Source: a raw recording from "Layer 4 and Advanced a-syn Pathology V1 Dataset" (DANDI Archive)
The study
Alpha-synuclein preformed fibrils, which seed Lewy-like aggregates, were injected into mouse primary visual cortex (V1), and neuronal calcium was imaged there months later. The files do not say whether this mouse got fibrils or was a control.

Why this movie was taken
It is one of many runs, visual or spontaneous, collected to follow V1 activity; this one was not chosen for what it shows. Live Thy1-jRGECO1a mouse 1222, 12 months after injection, two-photon imaging. jRGECO1a, a red calcium indicator in excitatory neurons, brightens when they fire; it does not label aggregates. The run is labelled DG, read as drifting gratings; stimulus times are not stored. Left: fluorescence. Right: same field, rise above each pixel's 30th percentile in this clip, 0% (black) to +52% (white); fine speckle is noise and embossed edges are tissue motion. Imaged at 10 Hz, 4 raw frames averaged per frame (0.4 s), smoothed in time and space, rigidly aligned; brief events are blurred. Bleaching is not corrected. The clip is 59.6 s (raw frames 56-655 of 1500). Scale not recorded; view may be rotated or mirrored.

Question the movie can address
Which parts of the field, if any, change in brightness during the run, when, and do they change together or separately?

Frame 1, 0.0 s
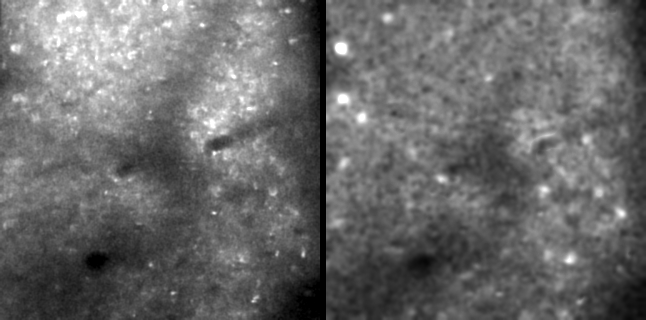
The system is a patch of excitatory circuitry in the primary visual cortex of a living mouse. Pyramidal cell bodies sit within neuropil, the mesh of their dendrites and axons, and blood vessels, which carry no indicator, probably account for the dark oblique tube and the dark round gap. When a neuron fires, calcium enters through voltage-gated channels, binds jRGECO1a and brightens it; the signal then fades over hundreds of milliseconds as calcium is pumped out. In healthy V1, drifting gratings drive neurons tuned to their orientation and direction, while locomotion and arousal shift many cells together. Seeded alpha-synuclein aggregates could disturb that balance, but this mouse's treatment is unknown and aggregates are not labelled.

At the start, a sparse set of neurons appears active: three compact spots near one edge, and several more on the far side of the oblique vessel, stand well above their own baselines, while many structures bright in raw fluorescence do not. Bright resting fluorescence therefore does not mean current firing. The neuropil is also modestly raised across most of the field, which could be shared synaptic and axonal activity or simply indicator not yet bleached. The paired bright and dark edges along the vessel indicate tissue displacement, not calcium.

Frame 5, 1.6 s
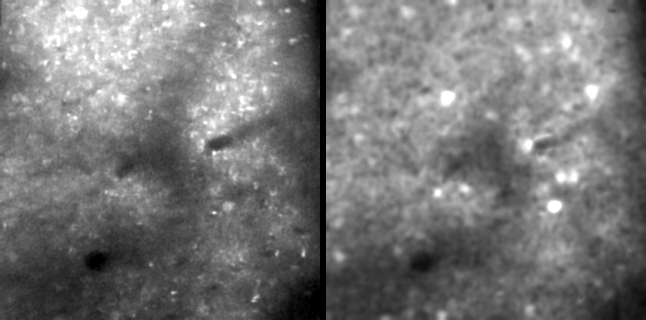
The active set of neurons turns over within about a second and a half, so firing passes between cells rather than rising in all of them at once. The three cells near the edge dim below notice by 1.2–1.6 s, consistent with calcium being cleared after their spiking stopped. Meanwhile other cells join in sequence: a round cell body beyond the vessel, now also visible in raw fluorescence, and a cell on the opposite side brighten by 0.8 s; a mid-field cell starts at 1.2 s and strengthens; a neighbouring pair beyond the vessel and another cell toward the far margin stand out at 1.6 s.

The neuropil between them also lifts, by about 5% by 0.8 s, suggesting shared input on top of cell-specific firing. A change of grating could recruit differently tuned cells this way, but so could spontaneous activity, and stimulus times are missing. The spot at the vessel's tip brightens by nearly a fifth from 0.4 s, far more than the slight tissue displacement could produce there, so it is probably a real cell beside the vessel.

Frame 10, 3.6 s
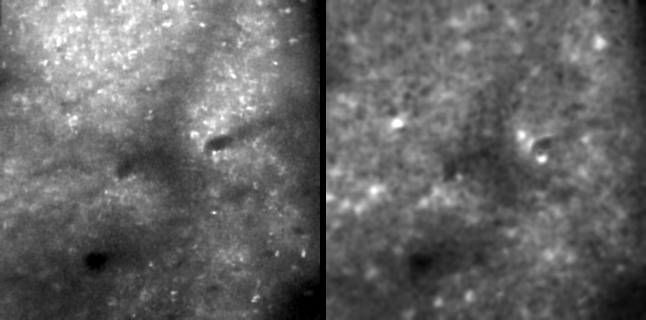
The first ensemble shuts down nearly together and a different set of neurons takes over. The mid-field cell, the pair beyond the vessel and the far-margin cell hold their signal until 2.0 s, then drop sharply by 2.4 s; the round cell lasts slightly longer, fading by 2.8 s. This fits spiking stopping and calcium being cleared. The neuropil dims by about 6% over the same interval. Steady bleaching could account for roughly half of that, so shared drive probably fell too.

Replacement is staggered: two cells toward the far margin brighten at 2.4 s, a cluster near the opposite edge by 2.8 s, and another cell on that side by 3.2 s. This resembles a change of drive to differently tuned cells, but spontaneous turnover would look similar.

Just off the vessel tip, a distinct cell rises at 2.0 s and persists as the tip spot fades. Another compact spot along the vessel's flank rises from 2.8 s. Both gain a fifth or so in brightness while the tissue hardly moves, so both are probably neurons lying against the vessel wall.

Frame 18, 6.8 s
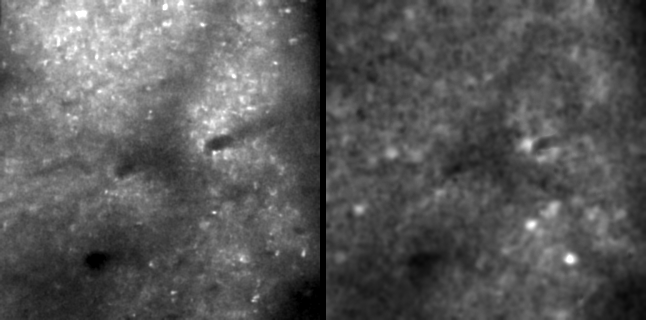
Two further turnovers of the active ensemble follow, and firing moves from one part of the field to another. The previous set is fading by 4.0 s and largely silent by 4.8 s, when several separate neurons across the brightly labelled region are already up; one is also visible in raw fluorescence. These stay raised through 5.2 s, then weaken at different rates: the cell near the margin still shines at 5.6 s, but the group is nearly gone by 6.4 s.

Across the oblique vessel, on the side of the round gap, one neuron rises strongly by 5.6 s and holds through 6.8 s, joined by a cell toward the opposite edge by 6.4 s and two nearby cells at 6.8 s. Its long signal probably reflects repeated spiking rather than slow clearance alone.

The neuropil lifts around 5.2–6.0 s and dims by 6.8 s while these cells remain bright, so shared and cell-specific activity partly separate. Successive gratings or spontaneous turnover could both explain this. The vessel-tip cell brightens again at 5.6–6.8 s, by about a quarter and without matching tissue movement, so it probably fires a second time.

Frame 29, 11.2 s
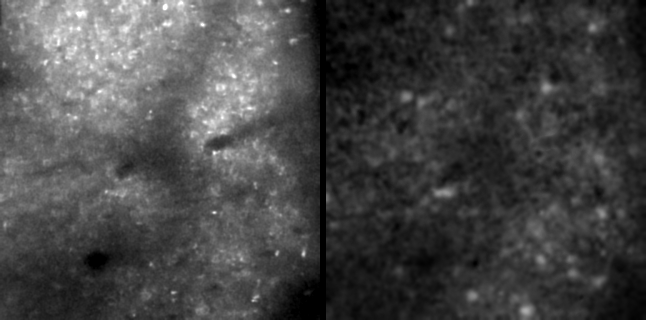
Firing keeps rotating through small groups of neurons, and some cells are recruited again. The strong neuron on the round-gap side of the oblique vessel is quiet by 7.6 s. In the brightly labelled patch across that vessel, a cell begins rising at 7.6 s and peaks at 8.4 s, when it also stands out in raw fluorescence. It is fading by 8.8 s and lost by 9.6 s, then rises weakly again by 11.2 s. A far-margin cell stays active from 7.6 to 9.6 s before a neighbour replaces it at 10.0–10.4 s, while several cells near the opposite edge rise at 8.4–8.8 s and then subside.

The neuropil dims at 9.6 s, recovers by about 4% at 10.0–10.4 s as another scattered ensemble appears, and falls by about 7% by 11.2 s. Bleaching cannot produce that rebound or so quick a fall; fluctuating shared input probably does. Several cells stay raised despite the final drop, separating local firing from the shared signal. The elongated spot beside the smaller dark vessel appears while the tissue is still, so it is probably a firing cell with part of a dendrite, or two touching cells.

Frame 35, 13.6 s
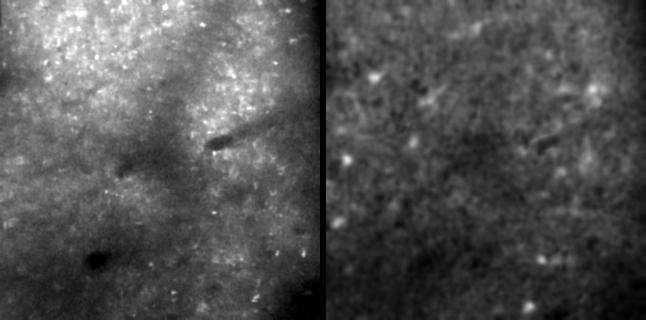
The local network passes through a near-silent trough and then reactivates broadly. The ensemble seen at 11.2 s fades by 12.0 s. By 12.4 s almost no cell stands out and the neuropil is at its lowest so far, well below the steady decline expected from bleaching, as if shared drive had been withdrawn and calcium cleared. The elongated spot beside the smaller vessel outlasts its neighbours, peaking at 11.6 s before vanishing by 12.4 s.

The neuropil recovers slightly at 12.8 s, then jumps across the field at 13.2 s. By 13.6 s it has gained about 10–13% everywhere except the tissue beyond the oblique vessel, which gains about half as much. Several neurons join it: one in the brightly labelled patch, one near the adjacent edge and one toward the far margin strengthen through 13.6 s, when further cells appear. A common input, visual or arousal-related, probably drives this; in mouse V1 the neuropil responds to gratings and also swings coherently without them (PMC5519560). The small, bright puncta do not brighten with it, which argues against a focal change. The slender streak could be a dendrite leading to a firing cell.

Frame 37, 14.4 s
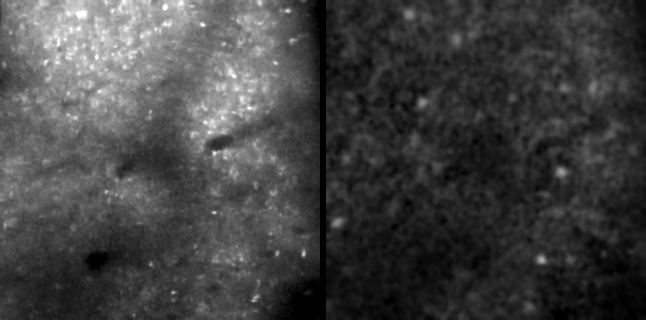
The broad reactivation is brief: shared activity falls away within about 0.8 s, while a few neurons remain active. The neuropil dims slightly by 14.0 s and then further by 14.4 s, about 5% below its peak. Over the same interval, two neurons along the near edge and the group at the far margin lose most of their signal. A common input probably ended and calcium was cleared.

Not every cell follows. A neuron just across the oblique vessel, faint at 13.6 s, strengthens by 14.0 s and still stands out at 14.4 s. Another on the round-gap side and one at the near edge also outlast the neuropil, so their own spiking probably continued. Two other cells in the brightly labelled region emerge weakly at 14.4 s.

The streak shrinks to a compact, soma-sized spot as its dark neighbour fades, at the same place where a cell was active at 10.0–11.2 s. A firing cell body is therefore likely there, and the elongation was probably a proximal dendrite.

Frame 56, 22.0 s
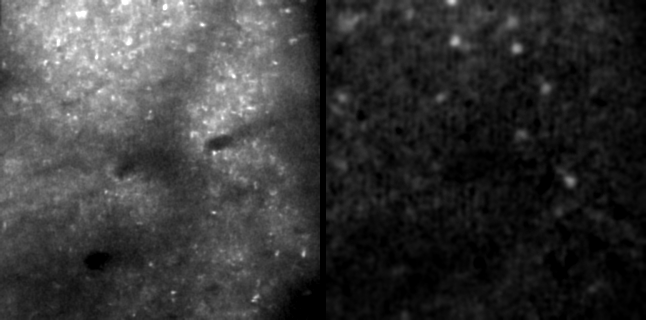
Some of the same neurons are recruited again, in overlapping groups separated by a quiet period. The ensemble from 14.4 s is mostly gone by 15.6 s, and a strong new one stands out at 16.8 s, including two adjoining neurons just across the oblique vessel and one deep in the brightly labelled patch. Almost all are silent by 18.4 s. Activity returns by 19.6 s and is most widespread at 20.0–20.4 s, when the neuropil has gained several percent; by 20.8 s the shared signal is already falling while the strongest cells still shine.

At 22.0 s several members of the 16.8 s group are active again while others stay quiet, which probably reflects shared tuning or connectivity; a repeated grating or spontaneous replay could both do this. The adjoining neurons differ: one dominates at 20.4–20.8 s, its partner at 22.0 s, so proximity alone does not set their firing. A neuron between the smaller vessel and the nearby margin follows another schedule, active at 15.2–17.2 and 19.6–21.2 s.

At 22.0 s these cells stay bright after the neuropil has fallen back from its peak, again separating local from shared activity. The spot near the vessel tip is the neuron just off the tip that fired at 2.0–4.4 s, now active again.

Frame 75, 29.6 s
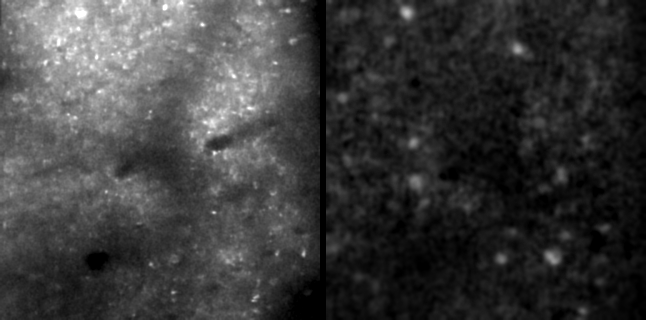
The network swings from cell-specific firing through another lull into a shared reactivation. By 23.2 s most of the 22.0 s group is silent and the neuropil has dimmed. A strong ensemble nevertheless stands out at 24.4 s, led by a neuron beside the oblique vessel's tip that also brightens in raw fluorescence, so local spiking does not need a raised neuropil signal. That neuron is quiet by 25.6 s, while two cells on the opposite side of the vessel, at their strongest at 25.2 s, stay bright, probably because they kept firing.

By 27.2 s nearly all are silent. The neuropil then gains about 8% in 0.8 s, peaking at 28.0 s across most of the field but only weakly beyond the oblique vessel. A cluster in the brightly labelled patch is brightest at 28.4–28.8 s, slightly after the neuropil, fitting renewed common input. By 29.6 s that cluster has given way to scattered cells while the neuropil stays partly raised.

One neuron near the edge is active at 22.0, 25.2 and 29.6 s with largely different partners. It therefore probably joins several ensembles, through a recurring stimulus or spontaneous recruitment.

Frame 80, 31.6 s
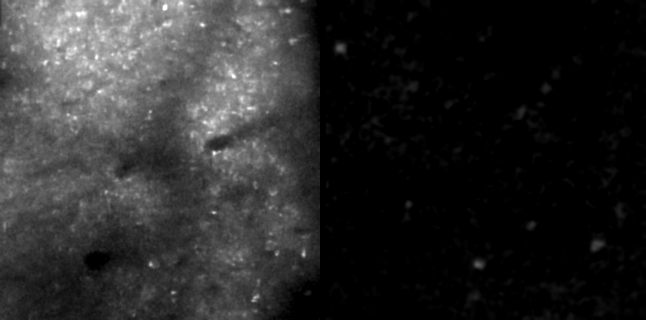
The network falls back toward a trough, and a few different neurons start firing as the shared signal drains away. Most of the 29.6 s ensemble holds through 30.0 s, including the two cells flanking the smaller vessel. These cells weaken together by 30.4 s and are gone by 30.8 s, fitting an end to spiking followed by calcium clearance. The timing is not uniform: one neuron in the brightly labelled region lasts to 30.4 s and lingers faintly, while another nearby only rises at 30.4 s and is already fading at 30.8 s.

The neuropil declines from 30.4 s and is still falling at 31.6 s, by then some 8–9% below its level at 30.0 s. Bleaching is far too slow to do this, and the tissue hardly moves sideways, so common input has probably been withdrawn.

By 31.2 s a sparse new set appears, at the near edge, on the round-gap side and toward the far margin. These cells persist at 31.6 s, so their spiking does not depend on a raised neuropil signal.

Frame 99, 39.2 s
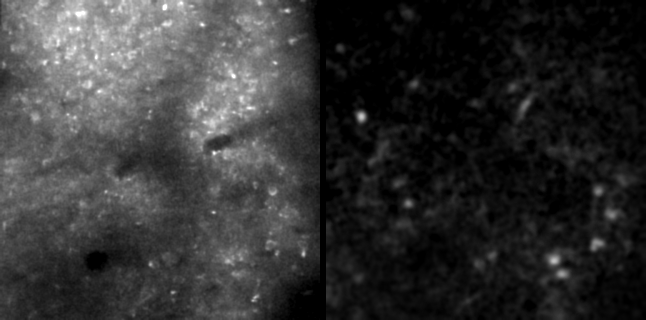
The network passes through a trough and then two brief shared reactivations, with strong cell-specific firing between them. The 31.6 s cells are nearly all off by 32.4 s, when the neuropil bottoms out. The neuropil then rebounds by about 10% across the whole field, peaking at 33.6 s with only a few cells, and has fallen back by 34.4 s. A strong ensemble appears afterwards, at 35.2 s, over neuropil that is no longer raised, so this recruitment does not need a continuing shared signal.

One neuron at the border of the brightly labelled region fires strongly from 34.8 to 37.2 s, also brightening in raw fluorescence, is off at 38.0 s and fires again at 38.8–39.2 s. A second site beyond the oblique vessel, toward the margin, one cell or a touching pair, is raised at 31.6, 35.2 and 39.2 s and fades in between, so renewed spiking, not slow clearance, explains its returns. A repeating grating or spontaneous recurrence could pace it.

The second shared rise peaks at 38.8 s, about 12% around the round gap and beyond the oblique vessel but only about 6% in the brightly labelled region. A cluster of cells beyond the vessel joins it; one was already active at 38.0 s. This tilt toward one side probably reflects input that differs across the field.

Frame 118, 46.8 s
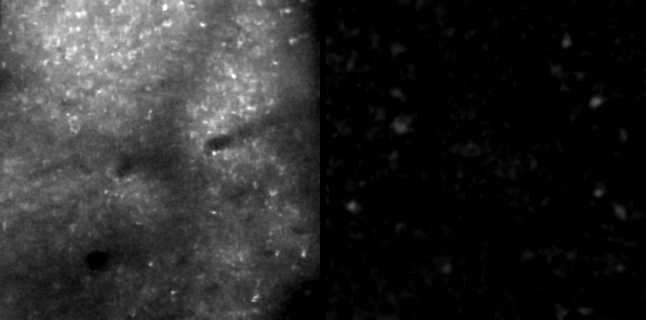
The network goes from a brief lull to another broad reactivation that drains away slowly, and a second, shorter shared burst follows. The neuropil dips at 39.6–40.0 s as the 39.2 s cluster shuts off, then gains 6–13% to a peak at 40.8 s. A different scattered ensemble is strongest slightly later, at 41.2–41.6 s, led by two neurons just beyond the oblique vessel's tip, one of them the cell on the vessel's flank that fired at 2.8–6.8 s.

Shared drive then withdraws unevenly: at 43.2 s the neuropil is back to its average in the brightly labelled region but still a few percent up around the round gap and beyond the vessel. By 45.2 s it is in a trough throughout.

The border neuron bright at 39.2 s is weaker at 41.6 and 44.4 s, then fires strongly from 44.8 s through that trough, brightening in raw fluorescence. At 46.0 s the neuropil rebounds by about 7% and several neurons on both sides of the field join it, two of them near the far margin, before most fade by 46.8 s. The border neuron is lost by then. A far-margin cell from the 38.0–39.2 s group returns weakly at 46.8 s, so individual recruitment outlasts the shared rise.

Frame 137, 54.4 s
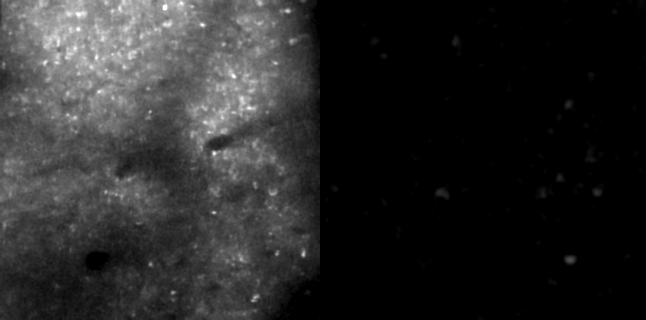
The network keeps cycling between brief shared rises and sparse firing. Most of the 46.8 s cells are off by 48.0 s. The neuropil then lifts by 4–8%, peaking at 48.8 s, and a group of neurons, mainly in the brightly labelled region, is strongest slightly later, at 49.2–49.6 s. By 50.4 s nearly all are silent, fitting a brief common input followed by calcium clearance.

One neuron at that region's border is active at 46.8 s, off at 48.0 s and on again at 49.2 s. Its raw signal outlines a ring, as expected of a soma whose nucleus excludes indicator, which supports real firing.

Further shared rises peak at 52.0 and 53.6 s. The first is stronger in the brightly labelled areas, about 6%, than around the round gap or beyond the vessel; the second is about 4–6% everywhere, so the shared input probably varies in how far it spreads. A neuron just beyond the oblique vessel's tip fires strongly at 53.2 s and is nearly gone by 54.4 s. Another, farther beyond the vessel, is raised at 48.0–50.4 s, is off at 52.0–52.8 s, and is strongest at 53.6–54.0 s, outlasting both neuropil rises.

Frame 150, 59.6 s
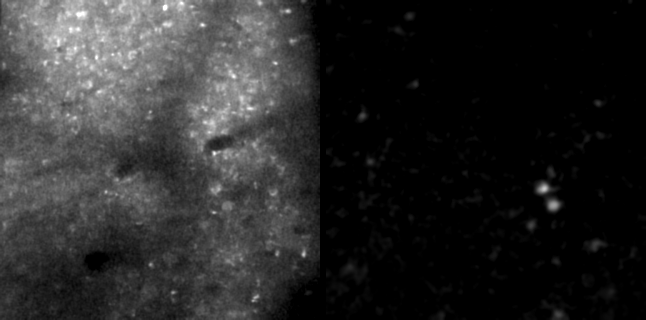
The network falls silent, reactivates once across the whole field, and ends with a small local burst. A neuron beside the smaller vessel and two cells in the brightly labelled region outlast the 54.4 s group, but nearly all are off by 56.0 s. The neuropil then jumps by about 9–12% everywhere, peaking at 57.2 s, as large as the reactivation at 13.6 s. One neuron just beyond the oblique vessel's tip, the same that fired at 53.2 s, gives the strongest response of the minute, about 75% above its surroundings at 57.2 s. A cell beside the round gap also fires. The shared signal is gone by 58.0 s. The neuron fades more slowly and is silent by 58.8 s, so a few extra spikes probably prolonged its calcium signal.

At 59.6 s two neighbouring neurons slightly farther from the vessel light up together, and both stand out in raw fluorescence, while the neuropil is only about average. Shared tuning or local coupling could explain the pairing, although both also fired apart: at 1.6 s one of them was bright after its neighbour had faded.

Over the minute, firing and neuropil have thus been only loosely coupled (correlation about 0.5). Without stimulus times, gratings and spontaneous activity cannot be told apart.

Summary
This patch of V1 contains excitatory neurons whose spiking admits calcium and brightens jRGECO1a, set in neuropil that reports pooled activity of many dendrites and axons. Throughout the minute, small scattered groups of neurons fired, typically for about one to two seconds, fell silent as calcium was cleared, and gave way to other groups. Two signals overlap in the neuropil. One is a smooth loss of about a quarter, mostly in the first 30 s. The other is a series of brief rises that do not weaken with time: about 10% at 13.6, 33.6 and 57.2 s, and 3–13%, depending on place, at 20.4, 28.0, 38.8, 40.8, 46.0 and 48.8 s. Between them the network was nearly silent, most clearly at 12.4, 32.4 and 56.0 s. Fluctuating common input plus cell-specific drive probably explains this. The smooth loss is probably bleaching: another grating run of this mouse, also clipped near its start, fades alike, while a spontaneous clip from mid-run is flat. Early adaptation of activity could add to it. In purified jRGECO1a mainly the calcium-bound form bleaches, and in V1 thin axons bleach more than cell bodies (PMC4846379).

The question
The movie answers this partly. Individual somata and the neuropil both change, together at some times and separately at others. Different neurons lead at 0.0, 6.8, 22.0, 39.2 and 57.2 s, showing turnover. The rises at 13.6, 33.6 and 57.2 s are the clearest shared changes. Neurons are bright during neuropil lows at 24.8, 37.2 and 45.2 s, showing separate change. Overall, cell firing follows the neuropil only loosely (correlation about 0.5, well above chance). Focal shift is an unlikely cause, because small resting puncta keep their contrast through the rises and fade little, and the compact spots by the oblique vessel's tip brighten far more than the slight displacement allows. Without stimulus times or treatment identity, the movie cannot assign this activity to gratings, spontaneous firing or alpha-synuclein.

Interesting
1. Most active neurons fire more than once, with changing partners. About 65 of the 80 clearest cells had at least two episodes; one at the border of the brightly labelled region fired at 0.0, 25.2, 36.8, 39.2 and 45.6 s. This could mean overlapping tuning or shared inputs. Recurrence is fairly sure, its cause unknown. Test: extract single-cell traces across all 1500 frames, compare coactivity with shuffled data, and align to recovered stimulus times.

2. Many small puncta stay bright and steady, losing only about 5–7% while the surrounding neuropil loses a quarter. They could be indicator trapped in lysosomes, known for jRGECO1a (PMC4846379) and for Thy1 lines (PMC6181368), or lipofuscin in an ageing brain. Their constancy is fairly sure, their identity a guess. Test: emission spectra, unlabelled age-matched mice, and LAMP1 staining.

3. Neurons fire through neuropil troughs, at 24.8 and 45.2 s, so local firing may partly escape shared drive. I am fairly sure of the separation, as it survives removal of the slow fade, but not of its cause. Test: neuropil-corrected traces with pupil and running records, plus a calcium-independent reference for focus.

